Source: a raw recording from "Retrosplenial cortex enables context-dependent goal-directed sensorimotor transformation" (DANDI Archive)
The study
Thirsty head-fixed mice learn to lick for water within 1 s of a 3 ms deflection of one whisker, but only during one of two background noises, which alternate every 20 trials; licking after a 10 ms tone is always rewarded. The authors ask how context changes the flow of cortical activity from sensation to movement.

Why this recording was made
It is one of many sessions, not chosen for what it shows. Left dorsal cortex is filmed through the cleared skull by widefield fluorescence; single cells are not resolved. GCaMP6f in layer 2/3 excitatory neurons (line inferred) brightens with population calcium; blood volume and movement also alter brightness. One dF/F panel, minus each pixel's 25th percentile, black -2.7% to white +5.8%, with no haemodynamic correction. Anterior right, lateral up, midline along the bottom; top right corner is outside the brain. Approximate positions (x from left, y from top, %): whisker S1 (36,42), whisker S2 (34,26), tongue/jaw S1 (61,41), tongue/jaw M1 (74,52), whisker M1/M2 (70,81), retrosplenial (43,90). Pink noise (whisker rewarded). Whisker deflections: 2.9 s (lick ~3.5 s, water), 16.9 s (lick ~17.3 s, water), 25.7 s (no lick). Other movements are unlisted. 200 frames, 0.15 s apart, each averaging 15 raw frames, so fast sequences are blurred.

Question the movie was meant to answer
Does cortical fluorescence change around whisker deflections and licking, where and when, and do the trials differ?

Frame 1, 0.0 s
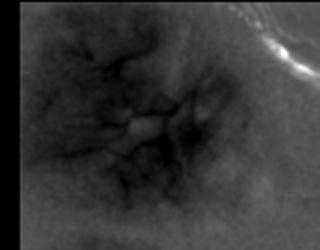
The layer 2/3 excitatory neurons across the left dorsal cortex are being read out as a population: GCaMP6f brightens when spiking lets calcium into them. From other work, a whisker deflection reaches whisker S1 through the brainstem and thalamus within about ten milliseconds, then S2 and whisker motor cortex; tongue and jaw motor cortex helps drive licking, through brainstem circuits. In pink noise a lick after the deflection earns water, so this thirsty mouse must turn a brief touch into a tongue movement. The test is whether these areas respond to deflections and licks, and whether trials with and without a lick differ.

Before any deflection, the cortex is quiet but not uniform. Frontal and midline areas, including retrosplenial cortex, sit near their own low baseline, while much of the somatosensory cortex lies below it, with one small, less dark patch between whisker and tongue/jaw S1. The darkest parts branch like surface vessels, so extra blood absorbing light probably contributes, perhaps after earlier activity; reduced neuronal calcium could add to it, and one frame cannot separate them. The bright rim at the anterolateral brain edge probably reflects slight movement rather than firing.

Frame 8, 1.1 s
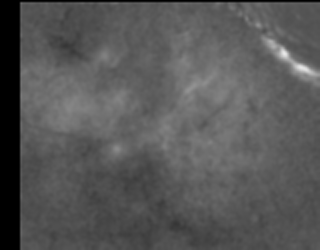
The somatosensory cortex comes out of its low state without any listed deflection, in separate regional bursts rather than one uniform rise. Cortex behind whisker S1, probably visual areas, and a lateral patch anterior to whisker S2 brighten by 0.6 s. The posterior patch then dims. At 0.9 s, as the remaining dark territory lifts quickly, whisker S1 rises by about 2.4% in a single step, with a compact spot at its centre; at 1.1 s it holds its level but stands out less, because posterior cortex is bright again around it, and a smaller spot shows medial to S1.

Such local rises within one or two frames suggest brief synchronous firing of layer 2/3 neurons, since blood volume usually changes more slowly. They may be spontaneous or follow unlisted whisking or body movement. The branching dark lines fade mainly over the first 0.6 s, which supports a vascular part to the earlier darkness. Whisker S1 can therefore brighten abruptly without a listed deflection, so a later rise there needs to be judged against this background.

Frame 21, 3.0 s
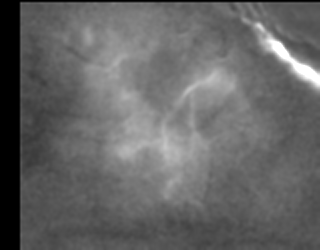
Whisker S1 and whisker S2 brighten together by 3.0 s, just after the deflection, by about 1.3% and 1.2% in one 0.15 s step while the rest of the cortex rises about 0.4%; posterior cortex stays near its baseline. This fits layer 2/3 neurons driven by whisker input, and it precedes the lick. In other work a brief whisker deflection likewise evokes two focal responses, in whisker S1 and S2 (PMC8285666). But the response lands on cortex that is already active: a focus medial to tongue/jaw S1, probably forelimb S1, has been bright since about 1.5 s and spreads toward hindlimb S1 by 2.7 s, along with a patch lateral to tongue/jaw S1. An unlisted body or face movement could drive that, so not all of the 3.0 s pattern can be credited to the whisker.

Earlier, the probable visual cortex brightened again from 1.5 to 2.4 s and faded by 2.6 s, more fluctuation without a listed stimulus. No distinct focus yet stands out in whisker or tongue/jaw motor cortex. The anterolateral rim flares at 3.0 s, suggesting brain movement; this, or vessel changes, may explain the bright vessel-like lines, which are unlikely to be neuronal.

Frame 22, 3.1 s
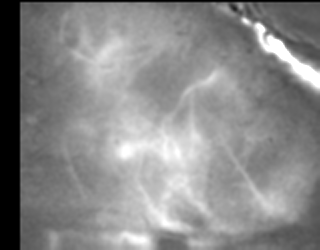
Most of the cortex brightens within about 0.15 s, still well before the lick at about 3.5 s, so the focal whisker response is largely buried. Whisker S1 rises a further 1.1% and S2 1.5%, no more than the cortex as a whole (1.7%), and the sharp patch just behind S2 lies on a vessel. S1 and S2 had already risen together, so an S1-to-S2 order cannot be resolved here, although 10 ms frames in other work show it, with whisker motor cortex following (PMC8285666). A new focus anterior to the whisker M1/M2 site jumps by about 3%, but in step with the paired bright and dark midline edges, so brain shift or blood could produce it as well as whisker signals preparing the lick. In that other work a calcium-insensitive reporter also brightened in midline and frontal regions. Tongue/jaw M1 shows no distinct focus yet.

The strongest diffuse rise is medial to whisker S1, in a compact spot and in probable forelimb S1, which was already active before the deflection. Body movement or its sensory feedback probably contributes, so this is not a pure whisker response. The sharp vessel lines and stronger anterolateral rim also suggest that the brain shifted, so retrosplenial brightening is uncertain.

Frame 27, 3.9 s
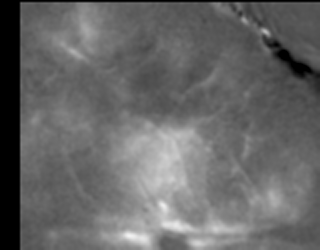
The activity around the deflection contracts into medial sensorimotor cortex as the lick begins, then declines. Probable limb S1 intensifies at 3.3 s, and by 3.5 s its peak lies at the anterior end, probably forelimb S1 bordering tongue/jaw S1, while the compact spot medial to whisker S1 fades. Because this rise starts before the lick, body movement or postural preparation and its sensory feedback are likelier drivers than licking alone. Tongue/jaw M1 still shows no clear focus at lick time; a brief local response could be blurred or masked.

From 3.5 to 3.8 s much of the cortex dims, the lateral somatosensory areas most deeply. Falling calcium probably dominates, with increased blood absorption possibly adding to the later darkness. The frontal focus near whisker M1/M2 outlasts the S2 response, but it fades in step with the bright midline patches, so continuing brain shift or blood change explains it at least as well as motor activity. At 3.9 s a new posterolateral patch, perhaps auditory cortex, brightens after the lick; water-delivery sound is one possible cause. The alternating rim still indicates brain movement.

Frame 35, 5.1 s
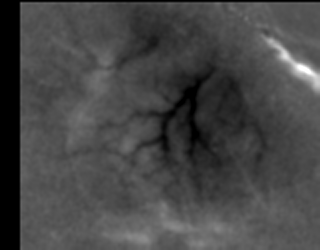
Limb-related sensorimotor cortex fires once more after the lick, and the cortical blood supply then responds, first over orofacial cortex. The probable forelimb S1 border brightens again at 4.1 s, perhaps with continued licking or body movement, then fades gradually through 4.7 s as calcium falls. The posterolateral patch is largely gone by 4.3 s, so its activity was brief.

From 4.7 s a dark tree emerges, and by 5.1 s it runs from a thick lateral trunk into fine branches across whisker, limb and tongue/jaw S1. This shape fits dilating branches of the middle cerebral artery, whose extra blood absorbs light. The trunk and the tissue around tongue/jaw S1 fall below baseline first, by 4.7-4.8 s, while limb S1 is still 1-2% above it and follows only at 5.1 s; calcium remaining in limb S1 may mask an equally early inflow there. The delay of about 1.5 s after the 3.1 s burst fits neurovascular coupling, and supports a vascular part to the darkness at 0.0 s. Darkening between the branches, extending toward tongue/jaw M1, probably mixes blood volume with falling calcium, so it cannot be read as neuronal suppression and could mask lick-related firing. A faint band posterior to whisker S1 at 5.1 s may be new calcium activity.

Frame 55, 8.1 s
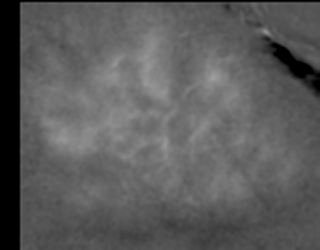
The vascular response spreads and then recedes, and the cortex returns to widespread activity with no listed deflection. Darkness first fills in around the arterial tree, deepest and widest at about 5.9 s when it covers roughly a third of the cortex, as blood probably reaches smaller vessels; it clears over 6.0-6.3 s. Whisker S1 is left as a compact, unbranched dark area at 6.6 s, from blood in its finer vessels, low calcium, or both.

Between 6.6 and 7.0 s, probable visual cortex, a patch between whisker and tongue/jaw S1, and frontal cortex near whisker M1/M2 brighten together, while whisker S1 lags. Such fast, separate rises suggest layer 2/3 firing more than blood clearance alone, and the midline stays flat, so the frontal patch is a credible calcium signal. The anterolateral rim reverses over the same period, so an unlisted movement may drive this state, although spontaneous activity remains possible. The patch anterior to whisker S1 is strongest at 7.2 s. The visual focus is compact at 7.7 s, then activity becomes more diffuse by 8.1 s and the midline dims. The formerly dark branches now look faintly bright, through reduced blood volume or brain shift, so part of the late brightening may not be calcium.

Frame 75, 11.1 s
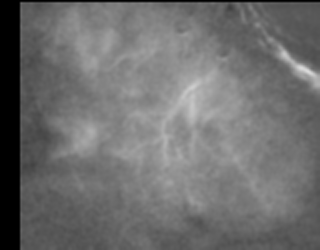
Limb-related sensorimotor cortex fires on its own, with no listed deflection. Probable visual cortex and a patch lateral to tongue/jaw S1 peak together at 8.6 s. By 9.2 s frontal and lateral cortex dim sharply while probable limb and trunk S1 lights up, then fades by 9.6 s. This territory also led around the first trial, so the repeat strengthens body movement over whisker input as its driver; the rim's reversal fits such a movement. The visual focus recurs at the same site, as expected from local firing.

From 9.6 to 11.1 s most cortex brightens gradually. The once-dark arterial tree is now bright and stays so although the rim reverses, favouring reduced arterial blood, probably constriction after dilation, over brain shift alone. Some of the slow rise may therefore be vascular. Patches in possible auditory cortex at 11.1 s appear without listed water delivery, so the 3.9 s patch there need not have been a water sound.

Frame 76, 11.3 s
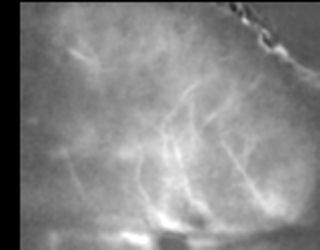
The mouse probably makes an abrupt unlisted movement, and limb-related cortex becomes active with it. Within one 0.15 s step, probable forelimb S1 brightens by nearly 2%, along with a weaker compact spot medial to whisker S1. Layer 2/3 firing could produce such fast, diffuse rises, while the visual focus fades and whisker S1 shows no distinct response.

The brain also shifts: medial vessels that were faint become sharp bright lines, strong bright and dark patches appear along the midline, and the anterolateral rim breaks into paired edges. Vessel constriction would be too slow to do this, so these lines and the retrosplenial brightening cannot be read as calcium. A frontal patch anterior to the whisker M1/M2 site jumps together with the midline, as at 3.1 s, so it is suspect too, and some of the broader rise may also be movement.

The compact spot, limb territory and frontal patch resemble the 3.1 s pattern, so that combination does not require a whisker deflection.

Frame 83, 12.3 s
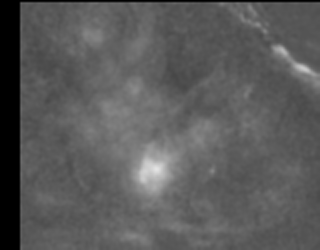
Limb sensorimotor cortex fires intensely with no listed deflection, and the activity then narrows and shifts backward within it. Probable limb S1 saturates the scale by 11.4 s, strongest toward the forelimb side, and stays that bright at 11.6 s while most other cortex is already dimming. By 12.0 s the activity forms an oblique band from near tongue/jaw S1 toward the midline, matching the forelimb-to-hindlimb axis known from other work. The forelimb end fades sharply by 12.3 s, leaving a compact focus in probable hindlimb S1. Feedback from a multi-limb movement, such as a postural push ending with the hind legs, could explain this order.

The rim flips from dark to bright by 11.7 s and the vessel lines fade, so brain shift contributes to the widespread dimming. The compact band outlasts that shift, so it is mainly layer 2/3 calcium. Whisker S1 shows only a faint patch at 12.0 s, and the frontal focus is nearly gone, so strong limb activity here needs neither a whisker deflection nor a sustained frontal response.

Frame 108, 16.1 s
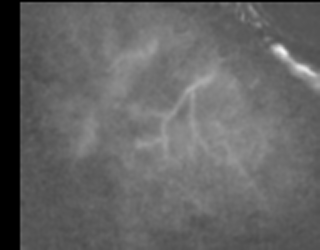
Limb-related cortex falls from intense firing to a low state, and the arteries then narrow as the second deflection approaches. By 12.9 s the hindlimb focus is gone and probable limb S1 is a shallow, largely unbranched dark area, only slightly below baseline; falling calcium and local blood inflow could both contribute. Layer 2/3 activity then probably moves between regions: lateral to tongue/jaw S1 at 13.5 s, broadly across limb S1 and a spot at the medial border of whisker S1 at 14.1 s, then probable visual cortex at 15.5 s, weaker by 16.1 s. None follows a listed deflection.

From 12.9 s the middle cerebral artery branches brighten progressively against their surroundings while the rim stays bright, favouring constriction over brain shift. No dark tree followed the strong limb firing, so intense limb activity alone does not open the large arteries; licking, arousal, slow vasomotion or the vessels' prior state may matter. Whisker S1 has no distinct focus at 16.1 s, but the vascular baseline is still changing.

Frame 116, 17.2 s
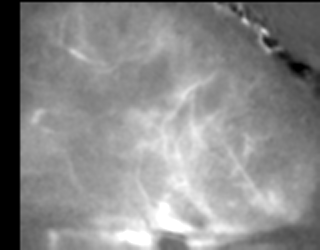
The cortex is engaged by the second deflection trial, but movement dominates what can be read before the lick. At 16.5-16.6 s, before the deflection, layer 2/3 activity probably rises in visual cortex and in a lateral patch at the anterior side of whisker S2, then weakens by 16.8 s, so S2 too has spontaneous activity. In the first frame after the deflection (17.0 s) whisker S1 and S2 rise together by about 0.5-0.6%, against 0.2% elsewhere. This fits a touch response half the size of the first trial's, but steps like it also occur without a touch, so it is not conclusive.

By 17.1 s most of the cortex has brightened, with a frontal patch anterior to the whisker M1/M2 site that jumps together with the midline. Diffuse brightening then grows across probable limb S1 and the anteromedial border of whisker S1 by 17.2 s, with no distinct whisker S1 or S2 focus. Sharp medial vessels, midline patches and the rim's reversal indicate a strong brain shift, so only the diffuse part is likely calcium. Body movement triggered by the touch, or preparing the lick, could explain it; at 11.3 s a similar pattern needed no deflection. Brightening near tongue/jaw M1 is vessel-like, so lick preparation there remains unproven.

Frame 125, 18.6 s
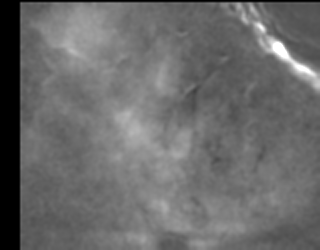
Around and after the lick at about 17.3 s, limb-related sensorimotor cortex carries the strongest activity, in two waves. Layer 2/3 neurons at the probable forelimb S1 border are brightest at 17.3-17.4 s, as in the first lick trial, and fade by 17.7 s, when whisker S1 and posterior cortex are dim. Probable limb S1 then brightens again across a wider area, reaching the medial border of whisker S1 and peaking near 18.1 s. This second wave grows as the midline patches and most medial vessel lines fade, so it is mainly calcium. Feedback from body movement or posture during licking could drive it, though 12.0 s shows limb S1 can fire without a listed lick.

Tongue/jaw M1 shows only vessel-shaped brightness. A lateral patch anterior to whisker S2, strongest at about 17.6 s, could reflect orofacial sensation.

By 18.6 s the limb activity has collapsed, leaving a weak patch at whisker S1's medial edge, while possible auditory cortex brightens, a later rise than after the first lick. The rim reverses, so movement contributes to this change. No full dark arterial tree has appeared yet.

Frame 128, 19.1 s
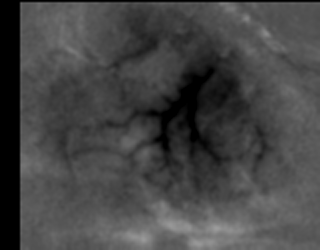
The middle cerebral artery dilates again after a rewarded lick, and its blood absorbs the light over the somatosensory cortex. By 18.8 s, about 1.5 s after the lick, the trunk and two main branches darken. By 19.1 s they are thick and black, with finer branches crossing whisker and limb S1 and reaching toward tongue/jaw M1. The rim barely changes from 18.8 s while the tree deepens, so this is not brain shift. The trunk appearing first need not mean dilation began there, since thicker vessels absorb more.

The delay resembles that after the first lick, whereas strong limb firing near 12 s produced no such tree. Licking, reward or arousal is thus a likelier trigger than limb activity alone, though two trials cannot separate these.

Possible auditory cortex fades, and weak patches persist between branches medial to whisker S1, probably residual calcium. Dimming elsewhere cannot be read as neuronal silence. The medial strip stays brighter, perhaps partly because it lies outside this arterial territory.

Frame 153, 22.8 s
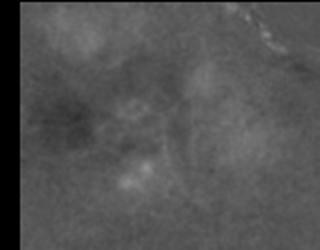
The second post-lick dilation reaches its full extent, and regional cortical activity becomes readable only once the blood clears. At 19.4-19.5 s the tree merges into a broad black shadow over somatosensory cortex, the widest so far, as blood probably fills the smaller vessels; part of it sits at the scale's floor. It shrinks abruptly by 19.7 s, leaving trunk and branches. By 20.3 s the tree is faint with a diffuse shadow, perhaps including low calcium, and it is nearly gone by 21.0 s, a time course resembling the first rewarded trial.

Layer 2/3 activity then probably returns region by region, with no listed deflection. Probable visual cortex brightens from 21.0 s, joined by limb S1 and the medial border of whisker S1 at 21.6-21.9 s. By 22.2 s the visual cortex has dimmed while limb S1 remains active, narrowing by 22.8 s to two compact spots, probably hindlimb or trunk S1. These local rises outpace the clearing blood, though unlisted movement may drive them.

At 22.8 s a weak, diffuse brightening includes tongue/jaw M1, without a listed lick, and possible auditory cortex is active again. Neither region's activity is therefore specific to rewarded trials.

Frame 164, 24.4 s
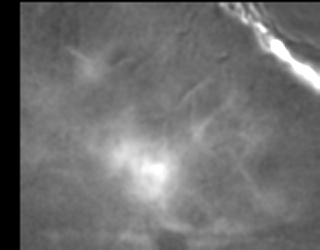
Limb-related sensorimotor cortex fires intensely again, about 1.3 s before the third deflection. The two small spots fade by 23.1 s, and probable limb S1 brightens diffusely at 23.4 s, then weakens at 23.7 s as sharp medial vessels and midline patches signal a brain shift. By 23.9 s a bright arc runs from the medial border of whisker S1 to the probable forelimb S1 border, around a dimmer centre. That centre, probably hindlimb S1, saturates by 24.1 s while the arc's forelimb arm fades. By 24.4 s a second focus remains behind it, perhaps trunk S1.

The midline patches are similar at 23.7 and 23.9 s, so the arc is mainly layer 2/3 calcium rather than shift. The forelimb-to-hindlimb order resembles 12.0-12.3 s and fits feedback from another postural movement, though none is listed.

Frontal cortex anterior to whisker M1/M2 brightens only modestly around a vessel, and tongue/jaw M1 and whisker S1 show no clear focus. The coming deflection may therefore meet a cortex already engaged by movement.

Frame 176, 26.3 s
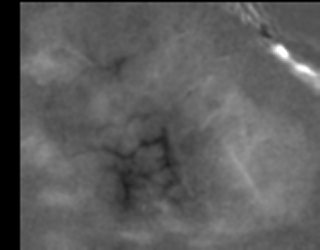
The third deflection probably does reach whisker S1 and S2, even though no lick follows. Limb S1 fires on before it: its hindlimb focus fades by 24.8 s, then re-forms by 25.1-25.4 s, when sharp vessels signal brain movement. At 25.8 s, the first frame after the deflection, whisker S1 and S2 brighten together by about 1.1% and 0.8% while the rest of the cortex rises 0.2%, close to the first trial's 1.3% and 1.2%. A spot at whisker S1's medial border, already present at 25.6 s, peaks with them. S2 fades first; whisker S1 is still patchy at 26.0 s and weak by 26.3 s. Frontal cortex, including tongue/jaw M1, is only diffusely bright, from before the deflection, without the abrupt shift of the lick trials. A missing lick thus need not mean missing sensation, though equally sharp rises in S1 occur without touch, so one trial cannot settle this.

Limb S1's arteries then dilate: faint branches at 25.8-25.9 s become a dark network by 26.3 s, densest where firing was strongest about 2 s earlier, and too soon to follow the touch. The large trunk does not darken with them. With no lick listed, this favours local neurovascular coupling and shows that licking or reward is not required.

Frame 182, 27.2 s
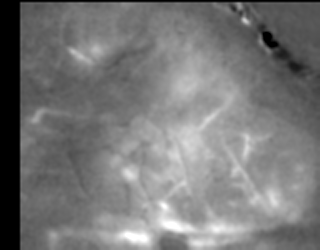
The arteries over limb S1 continue to dilate, until what is probably an abrupt unlisted movement re-engages sensorimotor cortex. By 26.7 s a diffuse shadow has thickened around the dark branches, which remain visible, probably as blood fills smaller vessels, with low calcium perhaps contributing. The shadow stays centred on the previously active limb territory, as local neurovascular coupling predicts.

The shadow begins to lift at 26.9 s and is largely overridden by 27.0 s, too fast for blood clearance. Layer 2/3 firing probably rises through limb S1, its forelimb border, a compact spot in probable hindlimb or trunk S1, and a patch lateral to tongue/jaw S1, while posterior cortex stays dimmer. Sharp vessels, midline patches and the rim's reversal show that brain shift also contributes, and a frontal patch anterior to whisker M1/M2 rises with the midline, so it may be part of that shift.

This pattern, much like those around both lick trials and at 11.3 s, now appears about 1.3 s after the deflection, beyond the reward window and without a listed lick. It therefore marks movement better than touch or a rewarded decision; whisker S1 has no distinct focus.

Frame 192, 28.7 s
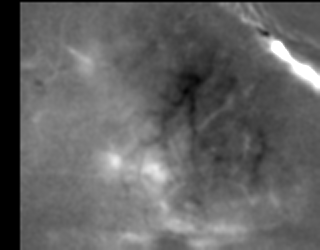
Activity passes from probable orofacial cortex to limb S1, and an arterial response follows. Layer 2/3 neurons lateral to tongue/jaw S1 fire in a compact focus that peaks by 27.6 s and fades by 28.2 s, while the rim stays dark, so brain shift does not explain it. An unlisted face movement, perhaps a late lick, could drive it. By 28.2 s probable limb S1 lights up from its forelimb border back toward whisker S1, then narrows by 28.7 s to two compact foci, probably hindlimb and trunk S1, a sequence resembling those near 12 and 24 s.

A dark arterial tree emerges at 28.5 s and is clear by 28.7 s, although the rim was already bright at 28.4 s. Its darkest part is the thick trunk, which holds most blood and so absorbs most, and between vessels the tissue around tongue/jaw S1 and the lateral patch is below baseline while limb S1 still glows. Dilation thus starts about 1.5 s after the 27.0 s burst and about 1 s after the orofacial focus. Local orofacial coupling is possible, but the shared trunk and the calcium remaining in limb S1 prevent assigning it to that focus; arousal remains possible too.

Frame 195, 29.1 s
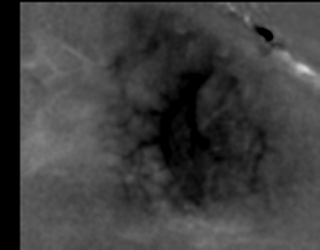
The middle cerebral artery dilates strongly without a listed lick, while the limb S1 activity ends. Its trunk and two main branches widen and blacken between 28.7 and 29.1 s, with finer branches toward whisker, limb and tongue/jaw S1. The rim hardly changes from 28.9 s, when the tree deepens most, so brain shift is not the cause. The probable hindlimb and trunk foci fade steadily and are almost gone, mainly through falling calcium, with blood absorption adding.

The clear tree follows the 27.0 s sensorimotor burst by about 1.7 s, close to the delay after the bursts of both lick trials. A shared movement or arousal signal could recruit the whole tree, as could dilation conducted back along the vessel wall, which in awake mice travels up pial arteries at about 1 mm/s (PMC7481125), fast enough for this step. Yet the 11.3 s burst produced no tree, so a burst alone is not sufficient.

A faint band behind whisker S1 may be new calcium activity or simply tissue outside this arterial territory.

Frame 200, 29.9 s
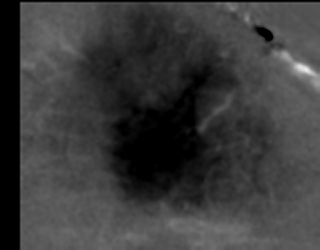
Blood moves from the large arteries into the smaller vessels of limb S1, as after both rewarded licks. From 29.3 s the trunk thins while the darkness between its branches fills in, and by 29.9 s probable limb S1, up to the medial border of whisker S1, is one almost unbranched dark area. The rim stays steady, so this is not brain shift. The darkness centres near forelimb S1, active at 28.2 s, and takes in the later hindlimb focus; the shadows after both licks had almost the same centre, so the arterial territory may set this shape as much as local firing does. Low calcium may add to it, and the area is at the scale's floor, so neuronal silence cannot be inferred. The band behind whisker S1 fades as posterior cortex dims gradually, leaving its origin unsettled.

Overall, cortical fluorescence does change around deflections and licks. Whisker S1 and S2 rise together in the first frame after all three deflections, clearly with and without a lick (3.0 and 25.8 s) and weakly in between (17.0 s). The lick trials add a broad sensorimotor burst missing just after the unlicked deflection. But similar bursts occur without either event, so movement and blood, with only three trials, prevent crediting that difference to touch or decision.

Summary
Layer 2/3 excitatory neurons of the left cortex fire in brief regional bursts, and their blood supply reshapes the signal seconds later. Before the first deflection, activity already fluctuated in whisker S1 and probable visual cortex (0.6-2.4 s) and in probable forelimb S1 (from 1.5 s). Whisker S1 and S2 then rose together at 3.0 s; at 3.1 s almost the whole cortex brightened, and activity narrowed to the probable forelimb S1 border around the lick. The second deflection brought only a weak S1 and S2 rise (17.0 s), then a broad burst (17.1-17.4 s) and a second limb wave (18.1 s). The unlicked deflection raised S1 and S2 about as much as the first (25.8 s), with no burst. Similar bursts came without a listed deflection or lick at 11.3-12.3 s and without a lick at 27.0 s; limb S1 also fired intensely at 24.1-25.4 s. Abrupt brain shifts accompanied many bursts, so unlisted movement is their likeliest driver. The frontal focus near whisker M1/M2 in these bursts rose and fell with the midline artefact, so it is not secure calcium. The middle cerebral artery branches probably dilated at 4.7-5.9, 18.8-19.5 and 28.5-29.3 s, with a more local network over limb S1 at 26.3 s. Diffuse shadows followed, widest at 19.4-19.5 s, and the arteries probably constricted at 9.6-11.1 and 12.9-16.1 s.

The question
Partly. Fluorescence changes around deflections and licks, but the movie does not establish their causes. The touch candidate is a joint rise of whisker S1 and S2 in the first frame after each deflection: about 1.3 and 1.2% (3.0 s, lick), 0.5 and 0.6% (17.0 s, lick) and 1.1 and 0.8% (25.8 s, no lick), against 0.2-0.4% elsewhere. The first and third are among the largest focal rises in the movie, though S1 rose more at 0.9 s with no stimulus. Response size therefore does not separate licked from unlicked trials here. Around licks, activity was strongest in limb-related S1 (3.3-3.5, 17.3-18.1 s), while tongue/jaw M1 showed no clear focus. Lick trials differ in having a prompt, broad burst, but the 11.3 and 27.0 s bursts show it is not specific. Three trials, movement, blood and 0.15 s averaging prevent separating touch, decision and licking; pink noise alone cannot test context.

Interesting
1. Limb S1 repeatedly fires from its probable forelimb border toward hindlimb or trunk foci (12.0-12.3, 23.9-24.4, 28.2-28.7 s). This could be feedback from a stereotyped postural movement, or an intrinsic travelling wave. I am fairly sure of the sequence, less of its cause. Paw video, limb-mapped S1 and anaesthesia or limb nerve block would separate them.

2. Arterial dilation does not simply follow firing strength: intense limb firing near 12 s brought only a shallow darkening (12.9 s), that of 24-25.5 s a local branch network (26.3 s), whereas full trees followed both licks and the unlicked 27.0 s burst. The trees' first darkening lay along the trunk and around tongue/jaw S1, so orofacial movement, arousal, vasomotion or the vessel's prior state might gate dilation. I have moderate confidence; face video, pupil tracking, reflectance imaging and arterial diameter measurements would test it.

3. Probable visual cortex brightens repeatedly at a similar site without listed stimuli (7.7, 8.6, 10.5, 15.5 s), and farther back at 21.6-21.9 s. It could reflect arousal, eye movement or spontaneous activity. I am fairly confident in the recurrence but not the area's identity; retinotopic mapping, eye tracking and darkness would test it.

